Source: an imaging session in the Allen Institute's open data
# Visual cortex in a mouse that sprints and stops every four seconds

This mouse had its own way of doing a visual task. It sprinted to about 55 cm/s, braked to a halt, licked the water spout and sprinted again, some 900 times in an hour. Its visual cortex therefore saw the same pictures at every phase of a fast, repeating movement, while the pupil, the usual gauge of arousal, differed on average by only 1% between sprinting and going slowly.

The cycle reached the excitatory cells of primary visual cortex in three ways. A small group that fired when a picture *disappeared* responded six times more strongly in a sprint than near a standstill, and fell silent just before each lick. Cells that fired when a picture *appeared* also seemed to be raised or lowered by running, but most of the lowering traced to the eyes, which shifted with the cycle. And one cell that looked as if it signalled stopping was in fact following eye movements in one direction, even on a blank screen.

## The circuit and the experiment

Layer 2/3 of primary visual cortex (V1) receives visual drive largely through layer 4 and passes its output to higher visual areas. Each excitatory cell there responds to particular patterns in a small part of the visual field, its receptive field. Local inhibitory cells and inputs related to movement adjust how strongly it responds.

The Allen Institute recorded 132 of these cells, 175 µm deep, in a four-month-old male mouse, using the calcium indicator GCaMP6f. Response sizes below are percentage changes in fluorescence (ΔF/F), which rises with firing, though not in strict proportion. The head-fixed mouse saw a natural image for 250 ms every 750 ms and earned water by licking when the image changed. A premature lick postponed the change, and a few flashes were omitted. The mouse had been trained on other pictures, and this was its third session with these eight. Five minutes of grey screen came before and after the task, and a short film, shown ten times, ended the session.

Forty-three cells (33%) responded reliably to one or more images, by at least 2% once the glow of the surrounding tissue was removed; a 1% criterion would admit about twice as many. Of the 43, thirty-eight responded to an image's appearance and are called onset cells here. Nine responded to its disappearance and are called offset cells. Four did both. All measurements come from this one session; published results and guesses are marked as such.

## 1. The mouse licked to a rhythm, while V1 followed the screen

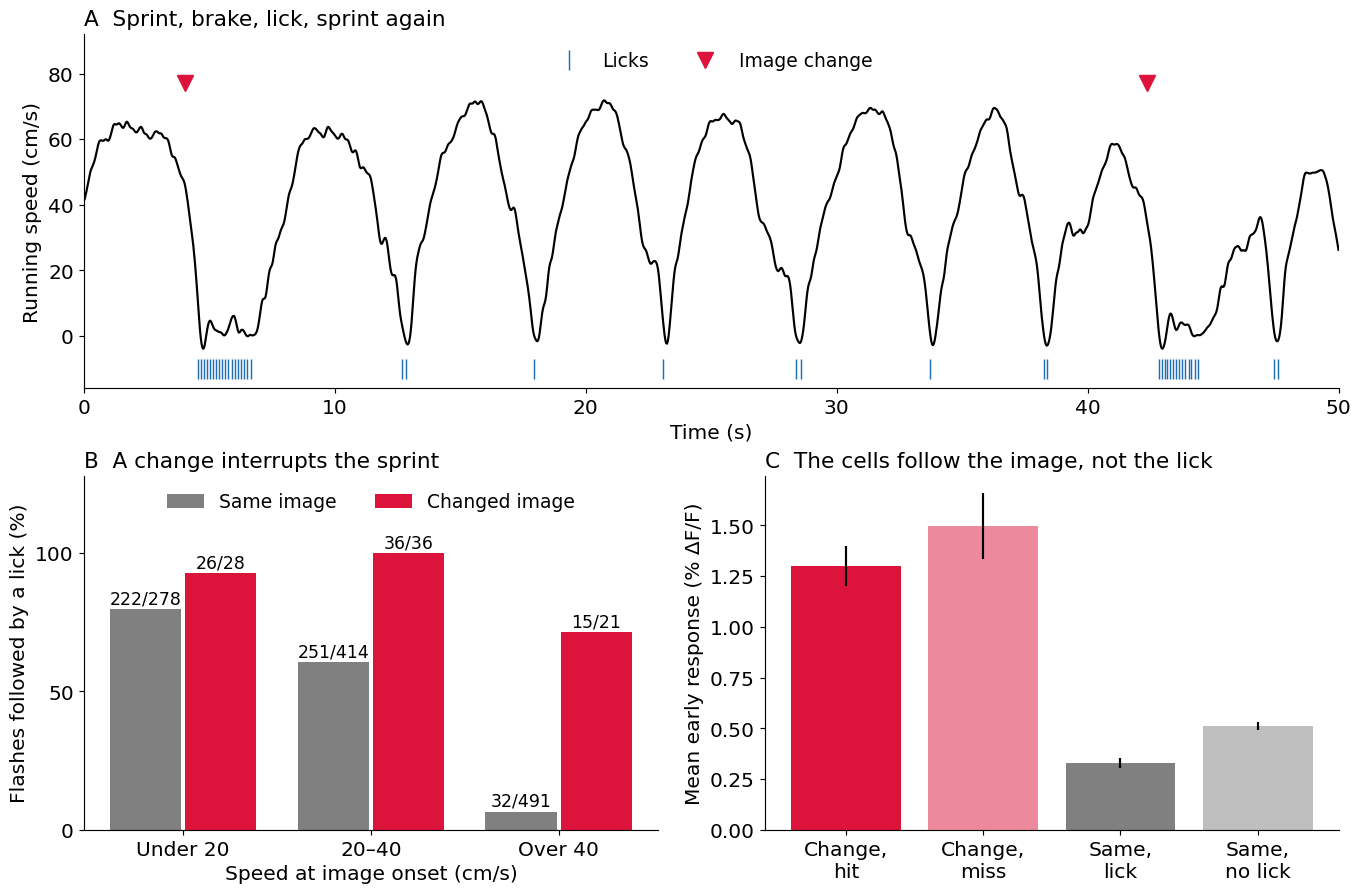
Bouts of licking came a median of 3.8 s apart, each at the bottom of a stop (panel A). Most were premature: 837 of 938 trials were aborted, and only 87 changes occurred. The rhythm did not need pictures. After the task ended, the mouse made 44 more bouts over 225 s in front of a grey screen. The flashes did shape its fine timing, however: 52% of unrewarded bouts began 0.3 to 0.5 s after a flash, twice the share expected by chance.

The mouse licked for 73 of 82 scored changes, but also for 9 of 14 sham changes, which might suggest that it was barely looking. Once it had slowed, it did lick after most flashes, but its sprints show that it was watching (panel B). When it was running above 40 cm/s and had not started a lick bout for three seconds, an unchanged image drew a lick 7% of the time and a changed image 71% of the time (15 of 21). A change could interrupt the rhythm.

The cells reported the change, whatever the mouse did next (panel C). In the first 200 ms, the population responded by 1.3% to changes the mouse caught and by 1.5% to the nine it missed. Five of those misses were merely late licks, so that comparison is weak. The hundreds of false licks are firmer evidence. Unchanged images followed by a lick evoked only 0.3%, less than the 0.5% evoked by those the mouse let pass. This patch of cortex showed nothing like an illusory change before a false lick. One plausible arrangement is that a timer elsewhere in the brain prepares each stop, an ordinary flash often releases the lick, and a large visual response can override the timer.

## 2. Responses to a vanishing picture grew sixfold with speed

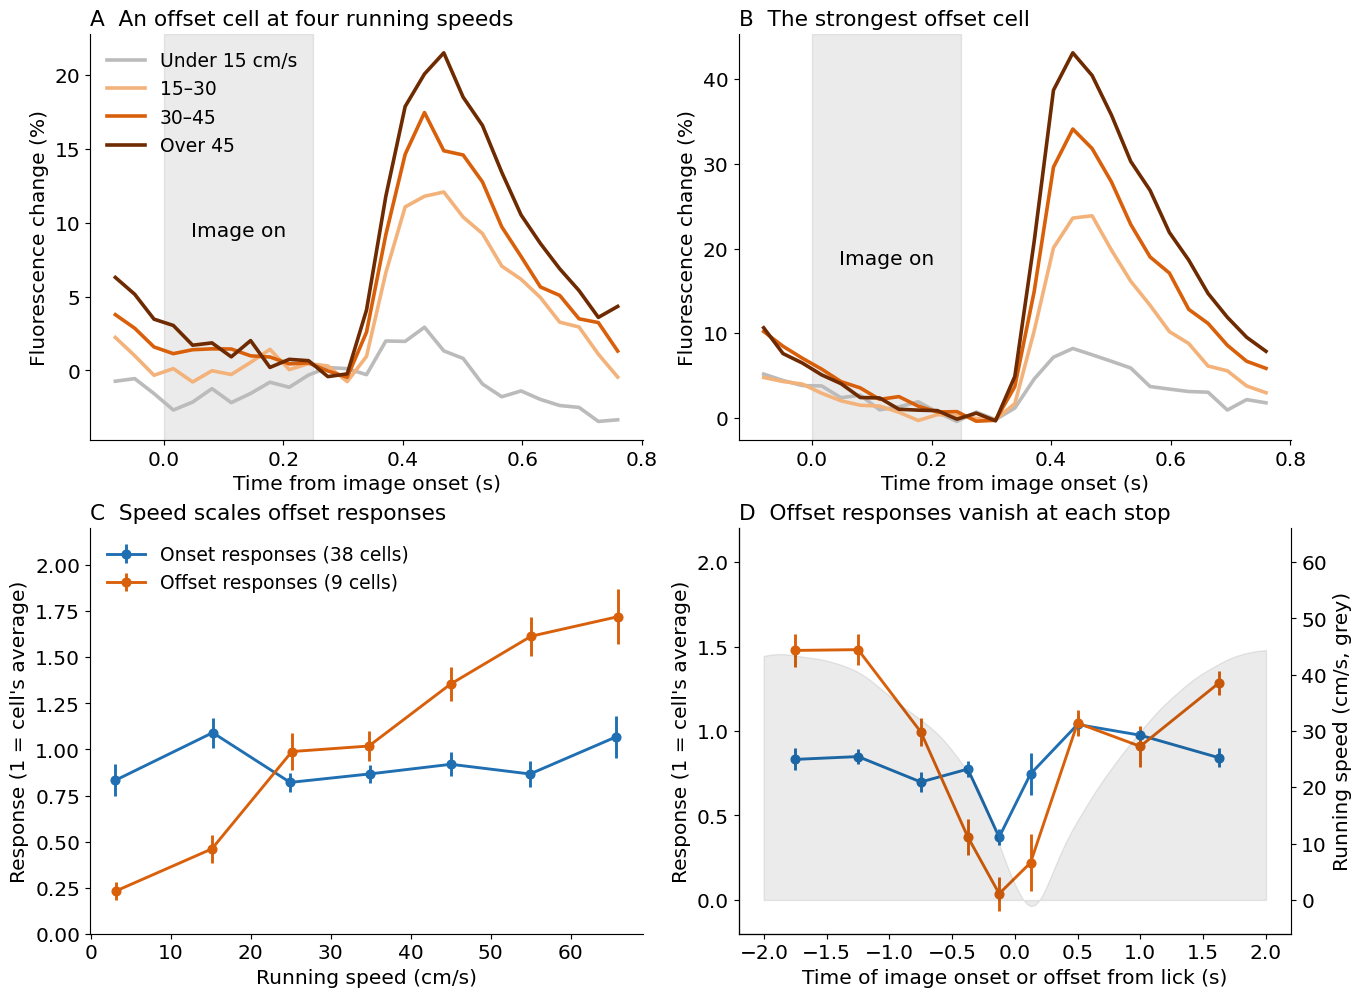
The nine offset cells reached half their peak about 100 ms after the picture gave way to grey (panels A and B). They were very selective, and eight responded to just one image. They did not fire when that image was omitted, so they were responding to its removal and not keeping time. In the four cells that also had onset responses, onset and offset belonged to different images.

Offset responses averaged 1.8% below 15 cm/s and 11.1% above 45 cm/s. All nine cells increased, eight of them clearly. The growth was graded and continued beyond 50 cm/s (panel C). Over the same range, the average onset response went only from 6.5% to 7.6%. In two of the four cells with both kinds, the onset response changed little while the offset response soared, in one case from 0.2% to 13%. That is hard to blame on a cell slipping out of focus or a uniform change in its excitability. In the third cell both responses grew together, and in the fourth the onset response shrank.

Eye position did not account for the effect. Among slow and fast flashes seen with the same gaze, offset responses still differed 4.5-fold. Licking is harder to separate, because this mouse licked whenever it stopped. The difference was about fourfold on flashes with no lick nearby. However, only four of the nine cells kept a clear speed effect once licking, acceleration, gaze, pupil and brain motion were all allowed for together.

A possible source of these responses is contrast reversal. When a dark patch returns to grey, that part of the screen brightens, so removing a picture resembles showing its negative. This fits the different onset and offset preferences, though four cells could easily show that by chance. Other work has found that V1 firing often dips below baseline after a stimulus ends in stationary mice, and that running reduces or removes the dip (Horrocks and colleagues, 2024, PMC11289260). My guess is that offset responses must compete with inhibition left over from the picture, and that running weakens this inhibition. No inhibitory cells were recorded here to test the idea.

## 3. The offset cells went quiet before the mouse had stopped

Offset responses switched off and on within each cycle (panel D above). In mid-sprint they were 1.5 times their session average. For images that vanished in the last quarter second before an unrewarded lick they were 0.04 times that average, effectively absent. About half a second after the lick they were back to average, although the mouse had regained only 16 cm/s. The collapse was just as deep when the eyes made no jump.

The cells ran slightly ahead of the wheel. At the same modest speed, 10 to 25 cm/s, their responses were 0.33 of average during braking and 1.16 during acceleration. They matched best the speed that the mouse would reach about 0.16 s later. Onset responses also dipped just before the lick, to about half their usual size, but more briefly.

The brain shifts slightly at each stop, and this could contribute. Yet the offset cells' resting brightness dipped by only 1 to 2%. The speed and timing of the effect suggest a signal tied to the command to run or stop, more than a slow change in arousal. A fast change in arousal remains possible, since the pupil swung by about 5% after each stop. One consequence is that the mouse's brief stop-and-lick coincides with the moment when these cells report the screen least.

## 4. Apparent suppression by running was mostly an effect of gaze

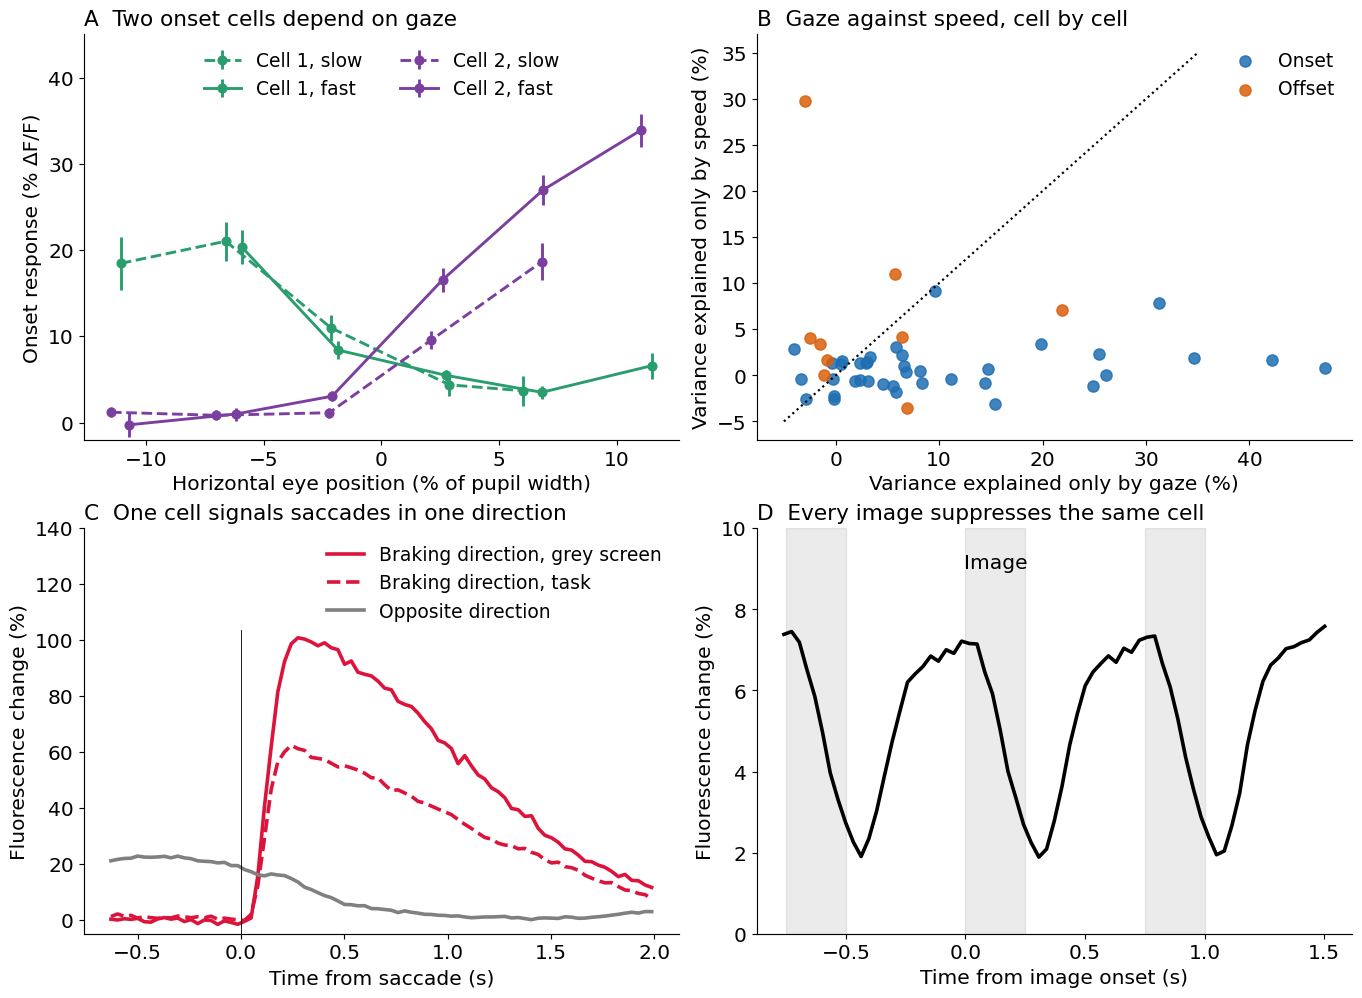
The flat average of the onset cells hid large individual differences. Twelve of the 38 responded clearly more at high speed and nine clearly less. This looks like two classes of cell, one enhanced by running and one suppressed.

But the eye took part in the cycle. It made about 14 saccades, or quick jumps, per minute. Jumps in one horizontal direction clustered around braking and licking, and jumps in the other came about a second after the lick, as the mouse accelerated. Gaze during sprints differed from gaze at low speed by about a tenth of the pupil's width, probably a few degrees.

That was enough to turn a cell's response on or off (panel A). Eye position predicted responses on held-out flashes, beyond anything speed could predict, in 26 of the 38 onset cells. Speed added to eye position in only eight. On average, 10% of the flash-to-flash variance was explained only by gaze, reaching 47% in one cell, and under 1% only by speed (panel B). Four of the nine offset cells depended on gaze too.

The nine cells apparently suppressed by running were the most misleading. Together they responded 0.35 times as strongly on fast flashes as on slow ones, but 0.91 times as strongly when gaze was matched. Only one remained significantly suppressed. Enhancement, in contrast, largely survived. The twelve enhanced cells responded about 2.2 times more strongly at high speed, and still 1.8 times at matched gaze. For the onset cells as a group, the gain at matched gaze was about 1.4.

The probable mechanism of the gaze effect is simple geometry. A small rotation of the eye slides an edge in the photograph into or out of a receptive field. Running is known to have mild and diverse effects on V1 pyramidal cells even when large eye deviations are excluded (Dipoppa and colleagues, 2018, PMC5946730). This session shows how much extra diversity can arise when gaze and gait move together.

## 5. One cell followed saccades and was suppressed by every picture

One strongly active cell fired around the stops and was almost silent in sprints. Its real trigger was the eye (panel C above). Across the task and the grey screen, it responded after 86% of 340 saccades in the braking direction and after 5% of 627 in the other. Stops without such a saccade left it nearly silent, while saccades more than a second from the start of any lick bout drove it fully. The two seconds after these saccades made up 15% of the time and held 87% of its activity.

It needed no picture. On the grey screen it responded to 57 of 59 such saccades, roughly doubling its fluorescence. It reached half its peak 0.12 s after the eye moved and stayed elevated for more than a second. Its average response there was 90%, and no other cell's reached 5%.

All eight images suppressed it (panel D above). Its inferred firing fell by 94% while an image was on, recovered in the grey gaps, and carried on when an image was omitted. During the film, which had no gaps, it answered only 2 of 16 saccades in its preferred direction. Three other cells were suppressed less deeply by images, to between a quarter and a half of their activity in the gaps. These four are a minimum, because calcium imaging cannot reveal suppression in a cell that is already silent.

V1 is known to receive a direction-specific, non-visual saccade signal from the pulvinar nucleus of the thalamus, which persists on a grey screen and with the retinas silenced (Miura and Scanziani, 2022, PMC9534749). This cell may combine such an input with broad inhibition evoked by images. Two things argue for caution. The published signal begins before the saccade and appears in many electrically recorded cells, whereas this one followed the movement and stood out in a single cell. Also, a saccade could bring the edge of the monitor into the cell's receptive field, making the response visual after all, although it hardly mattered where the eye landed. A recording in darkness would decide.

## 6. Eight well-chosen cells carried most of the image code

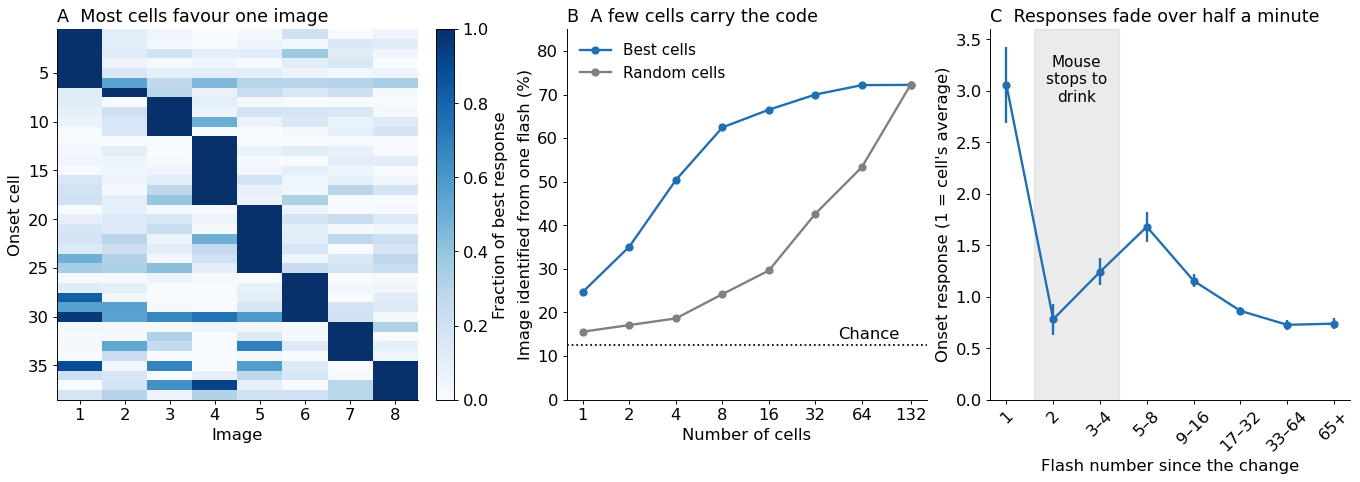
Of the 38 onset cells, 29 responded to only one image (panel A). The typical cell responded by 4% to its best image and by about a quarter of that to its second best. Two cells towered over the rest, averaging 70% and 46%. The stronger one answered 94% of flashes of its image and about 1% of all other flashes.

From a single flash, the whole population identified the image 72% of the time, on stretches of the session held out for testing. Chance was 12.5%. The best four cells reached 50% and the best eight 62% (panel B). Eight random cells reached only 24%, and 64 random cells 53%. Without the best eight, the remainder still managed 52%, so the code was concentrated but had some backup. Accuracy was 81% during sprints and 57% at low speed, a gain to which both stronger responses and the different gaze may contribute.

Running speed was more thinly spread. Sixteen random cells predicted 7% of its variance and all 132 predicted 32%. Some of that may not be neural, because the small shifts of the brain alone predicted about a quarter. The neuropil, the mesh of axons and dendrites around the cells, did better for speed (about 45%) and about as well for image identity (69%). Neither signal is therefore peculiar to these cell bodies, and the weakest cell responses may include some neuropil.

The majority that responded weakly or not at all included healthy visual cells. The film drove 23 cells reliably, and 19 of them had not met the criterion for any of the eight images. Those 19 had a median peak response of 34%. The two dominant image cells produced no large response to the film at all. The likely explanation is narrow tuning combined with a high firing threshold, so that eight photographs happen to suit only a few cells. A change of state may contribute, since the mouse stood still for 72% of the film, with its gaze shifted by a quarter of the pupil's width.

## 7. Responses kept fading for half a minute, and pauses and saccades partly refreshed them

Because the mouse kept postponing the change, an image typically repeated about 38 times, and once 211 times. This exposed a slow form of adaptation (panel C above).

Onset cells responded 3.9 times more strongly to the first flash of their image than to flashes from the seventeenth onward, and 34 of 38 showed a decline. The population's mean activity in the first 200 ms ranked a change above a repeat 82% of the time; sixteen random cells did so 66% of the time.

The decline was not smooth. Responses fell to a quarter on the second flash, while the mouse stood drinking, and then doubled as it ran again. That first drop probably mixes adaptation with the effects of stopping and drinking. A slower fade followed. In 43 long runs of one image, responses fell by 37% between flashes 5–12 and flashes 33–40, and by 35% after allowing for gaze and speed. They levelled off after roughly 25 s. Image identification fell too, from about 90% on the first flash to 67% after the sixty-fourth. Offset cells showed no extra response to a change, which usually found the mouse braking.

Two events partly restored the onset response. After an omitted flash it was about 45% larger than before, although no cell responded reliably to the omission itself. And late in a run, flashes arriving within 0.75 s of a saccade evoked responses 54% larger than flashes after three seconds of steady gaze, with 32 of 38 cells showing an increase. Part of this reflected where the eye landed: at matched gaze, the typical cell gained about 25%.

Depression of recently used synapses has been proposed as the memory behind this task (Hu and colleagues, 2021, PMC8480767), and it fits these observations. An omission gives the synapses time to recover, and a saccade may move the picture onto rested inputs. A general boost from the saccade or from the accompanying acceleration is also possible. The fade over tens of seconds suggests a second, slower process, such as accumulating inhibition.

## What this patch of cortex was doing

A few sharply tuned cells reported which picture was on the screen, and the size of their response reported how recently it had arrived. The mouse's own movements altered both messages within a second, by moving the picture across the retina and by changing how strongly the cells answered. The most striking dependence, that of offset responses on running, rests on nine cells in one animal with an unusual habit. Whether it holds when running, stopping and licking occur independently remains untested here.

